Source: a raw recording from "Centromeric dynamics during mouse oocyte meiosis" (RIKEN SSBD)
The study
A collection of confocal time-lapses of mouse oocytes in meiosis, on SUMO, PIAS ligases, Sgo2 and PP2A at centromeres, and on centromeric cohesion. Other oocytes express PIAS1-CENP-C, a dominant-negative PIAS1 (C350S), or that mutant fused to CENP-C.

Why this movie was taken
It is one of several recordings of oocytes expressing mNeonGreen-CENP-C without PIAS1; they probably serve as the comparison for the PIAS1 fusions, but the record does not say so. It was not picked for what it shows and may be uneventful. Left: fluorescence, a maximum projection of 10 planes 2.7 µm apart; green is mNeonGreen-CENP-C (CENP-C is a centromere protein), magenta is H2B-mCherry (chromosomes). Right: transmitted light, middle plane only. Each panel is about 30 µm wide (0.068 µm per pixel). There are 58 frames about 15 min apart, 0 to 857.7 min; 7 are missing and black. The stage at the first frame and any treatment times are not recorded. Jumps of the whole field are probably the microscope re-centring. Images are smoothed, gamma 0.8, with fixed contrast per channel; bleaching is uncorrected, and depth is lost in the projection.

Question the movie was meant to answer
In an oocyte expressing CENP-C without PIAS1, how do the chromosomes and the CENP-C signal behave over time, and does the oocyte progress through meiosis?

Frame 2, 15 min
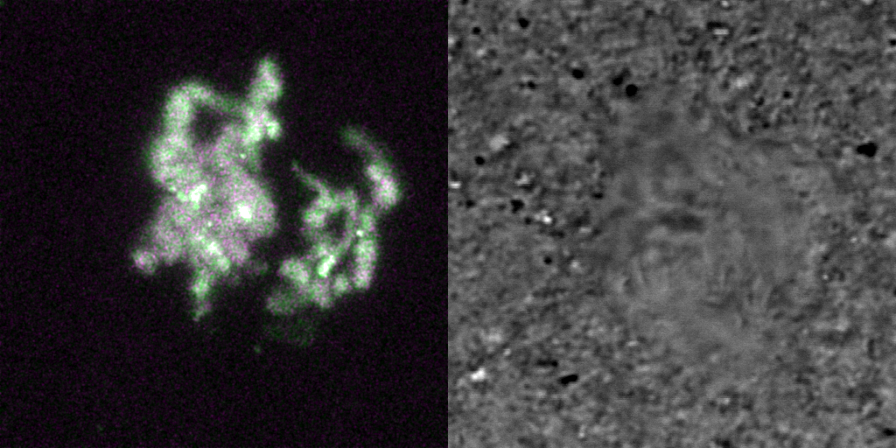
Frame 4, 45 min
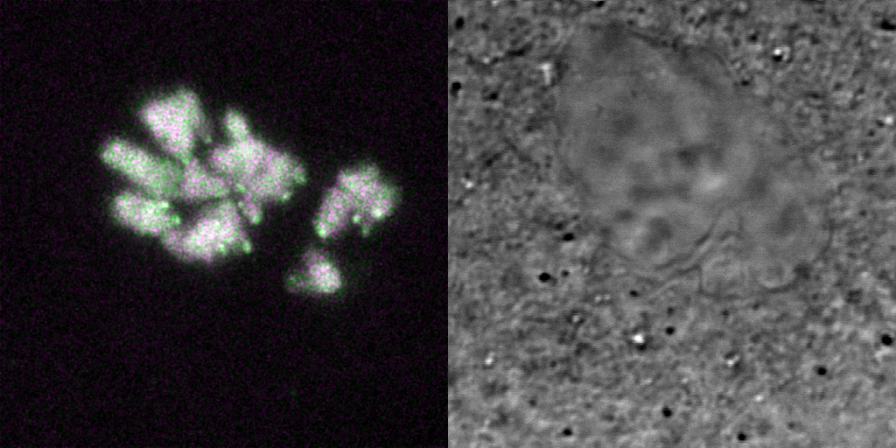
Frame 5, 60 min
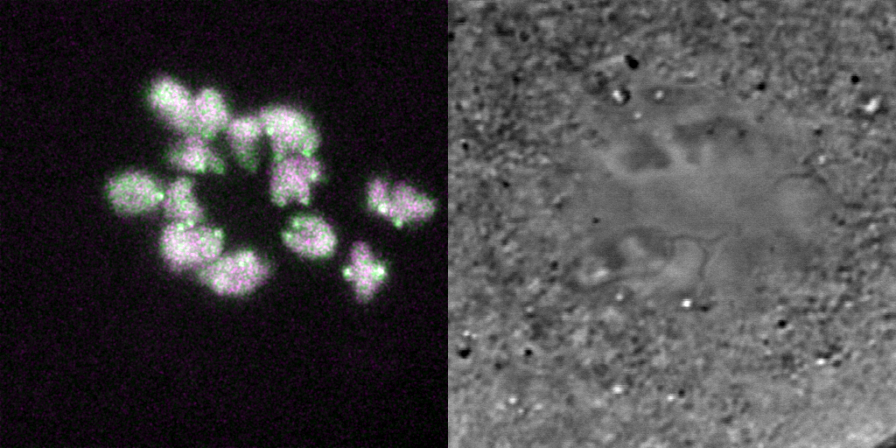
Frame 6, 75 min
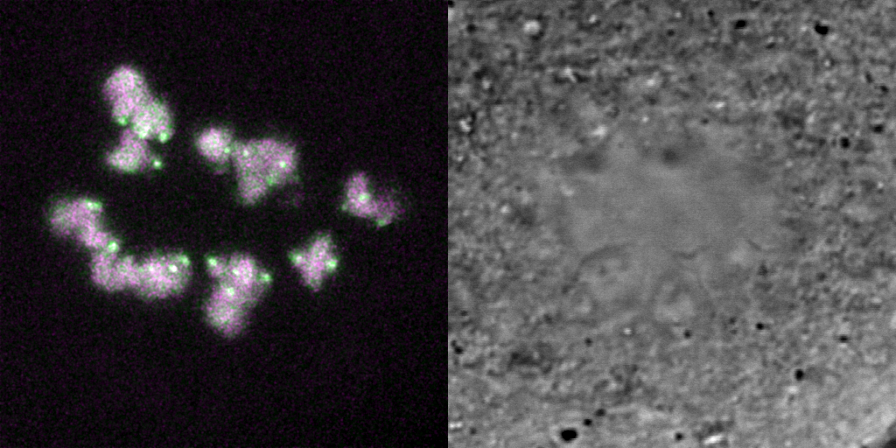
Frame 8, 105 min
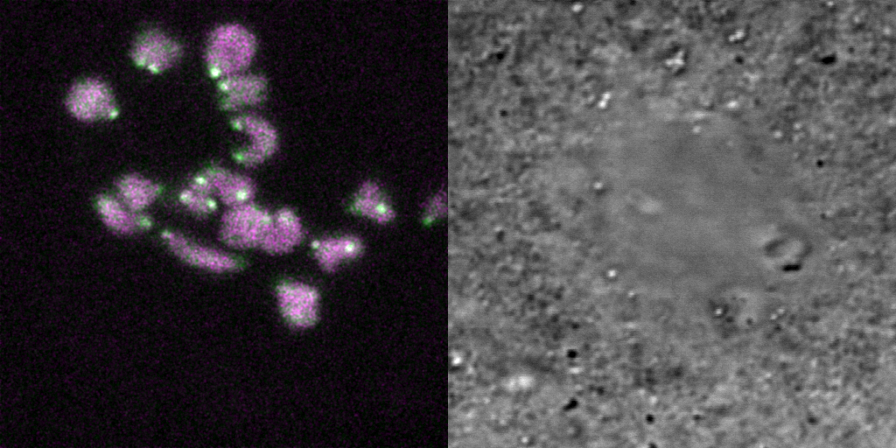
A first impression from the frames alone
CENP-C leaves the arms, returns at anaphase, and leaves again in the oocyte but much less in the polar body. Seen: mNeonGreen-CENP-C coats whole chromosomes after envelope breakdown. It falls about fivefold relative to H2B by 361 min, more than doubles again at 391-436 min, and drops to about a third in the oocyte by 451 min. The equally compact polar body set keeps nearly twice as much. Bleaching cannot restore signal, and the centromere dots gained only about a fifth when the arms doubled. Established: CDK1 activity falls at anaphase I and rises again for meiosis II. Inference: general chromatin affinity of CENP-C may be inversely tied to M-phase kinase activity, so arm CENP-C might report local M-phase state and show weaker re-entry in the polar body. Excess expressed protein may exaggerate or create the effect, and depth may contribute to the polar body difference.

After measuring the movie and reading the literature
A centromere protein briefly recoats chromosomes after segregation
In three of three mouse oocytes filmed through the first meiotic division, an added fluorescent centromere protein that had faded from the chromosome arms came back about two- to threefold around the time the chromosomes separated, and then left again within about 15 to 75 minutes.

The tests that would show a cause, such as CDK1 inhibition, stable cyclin B, a CENP-C mutant, an endogenous tag or raw planes, could not be run here. What follows is a measured pattern with an inferred mechanism.

Expressed CENP-C covers entire chromosomes after the nuclear envelope breaks down, then fades from the arms over hours. In L20 the centromere dots hold while arms fall about fivefold, so there the loss is not mainly bleaching; in the main movie dots also decline, so bleaching or turnover may contribute.

The coat then returns. In the main movie the two chromosome sets are apart and dim at 376 min; at 391 min arms are three times brighter at equal H2B, and the oocyte set, identifiable at 436 min, is still bright. By 452 min the oocyte is back to 0.061. The return is seen in 3 of 3 oocytes followed through meiosis I: 2.6-3.4x, 2.0-2.9x and 1.8-2.4x across H2B bins and background choices, against a largest step of 1.38x among 137 without anaphase. Two of two oocytes not seen to divide lack it. The second loss takes about 15 min in L21, mostly one frame in L16, but about 75 min in L5.

Could the projection make this? Compaction raises projected signal in both colours, and each movie is a smoothed, rescaled projection. Matching H2B and the separate chromosomes of L16 frame 34 make this unlikely as the whole cause, but only raw planes can exclude it.

The timing fits the low point of cyclin B1 (PMC6168559), and BAF shows the same kind of return (PMC7438335). Other measurements cut against a simple inverse link to kinase: intact nuclei, with low CDK1, have little arm signal, and it is about fivefold higher after breakdown. L16 arms drift up slightly before separation, L4 drifts up late without anaphase, and L21 dots also rise 1.3x. Whether CENP-C or chromatin changes is unknown.

The polar body keeps about twice the oocyte's arm signal in the main movie (0.125 against 0.061) and later in L16, but in L5 it loses the coat first: 2 of 3, so weaker re-entry is not a rule.

The nearest paper opened, PMC13679647, used mNeonGreen-CENP-C in mouse oocytes and reports kinetochore localisation in the passages read. The arm cycle is what remains new, in three oocytes with expressed, probably excess, protein. The source paper could not be read.

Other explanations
1. Chromatin changes, not CENP-C (for example loss of H3 phosphorylation): about 30%, not separable here.
2. Compaction or overlap in the projection as the main cause: about 12%. Against: the rise holds in three H2B bins and with separate chromosomes in L16. Not excluded, because matching projected H2B is not matching per plane. It may add to the polar body difference.
3. Depth or illumination near the cortex: about 5%. It would have to be strongly colour-dependent and reverse within a few frames.
4. New protein or a larger free pool: about 5% for the return; excess protein may be why any coat is visible.
5. Other or mixed causes: about 8%.
Polar body sub-claim, separately: weaker re-entry into M phase about 25%. In L16 the polar body fell (0.059-0.076, frames 41-43) and was higher later (0.092-0.107, frames 51-59). In L5 the polar body lost its coat first (0.028, 0.011, 0.008 at frames 30-32 against 0.075, 0.061, 0.057 in the oocyte); L5 carries a PIAS1 fusion. Degeneration, compaction or inherited pool fit equally well.

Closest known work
Nearest opened: PMC13679647 (passages): mNeonGreen-CENP-C from injected mRNA in mouse oocytes, same probe type; the passages describe kinetochore localisation and give no arm cycle, though its videos may contain one. Left as new: the timed loss, return and second loss on arms.
PMC7438335 (opened, passages): BAF is phosphorylated and free in mitosis and reassociates with chromatin in telophase; same kind of cycle, other protein, fly cells.
PMC6168559 (opened, passages): CDK1 inactivation timing in mouse oocytes; no CENP-C in the passages read.
PMC8942963 (opened, passages): CENP-C mobile in interphase, immobile in mitosis in chicken cells, and CDK1 phosphorylation favours CENP-A binding; centromeres, not arms.
PMC10721191 (opened, passages): CENP-C on ectopic chromatin in fly oocytes when CID is overexpressed; no anaphase return in what was read.
PMC5472775 (opened, passages): the CENP-C motif recognises the H2A-H2B acidic patch, a possible route to general binding.
PMC3480639, PMC4703885 (abstracts only): Repo-Man goes to bulk chromatin in anaphase after dephosphorylation or CDK1 loss; same kind, other protein.

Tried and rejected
Whole-mask G/R mixes arms and spots; replaced by spot-masked, H2B-matched pixels. Whole-frame matched values in a check mix oocyte and polar body sets in L5 from frame 29, so L5 was split, which showed a slower loss than the 15 min first stated. PIAS1(dn) L12 is nuclear before and excluded from chromosomes after breakdown; it argues against bleed-through of H2B but is not an unrelated chromatin binder. Cytoplasmic depletion during the rise was not testable, as background is near black level. The script error in a check was made good by checks.

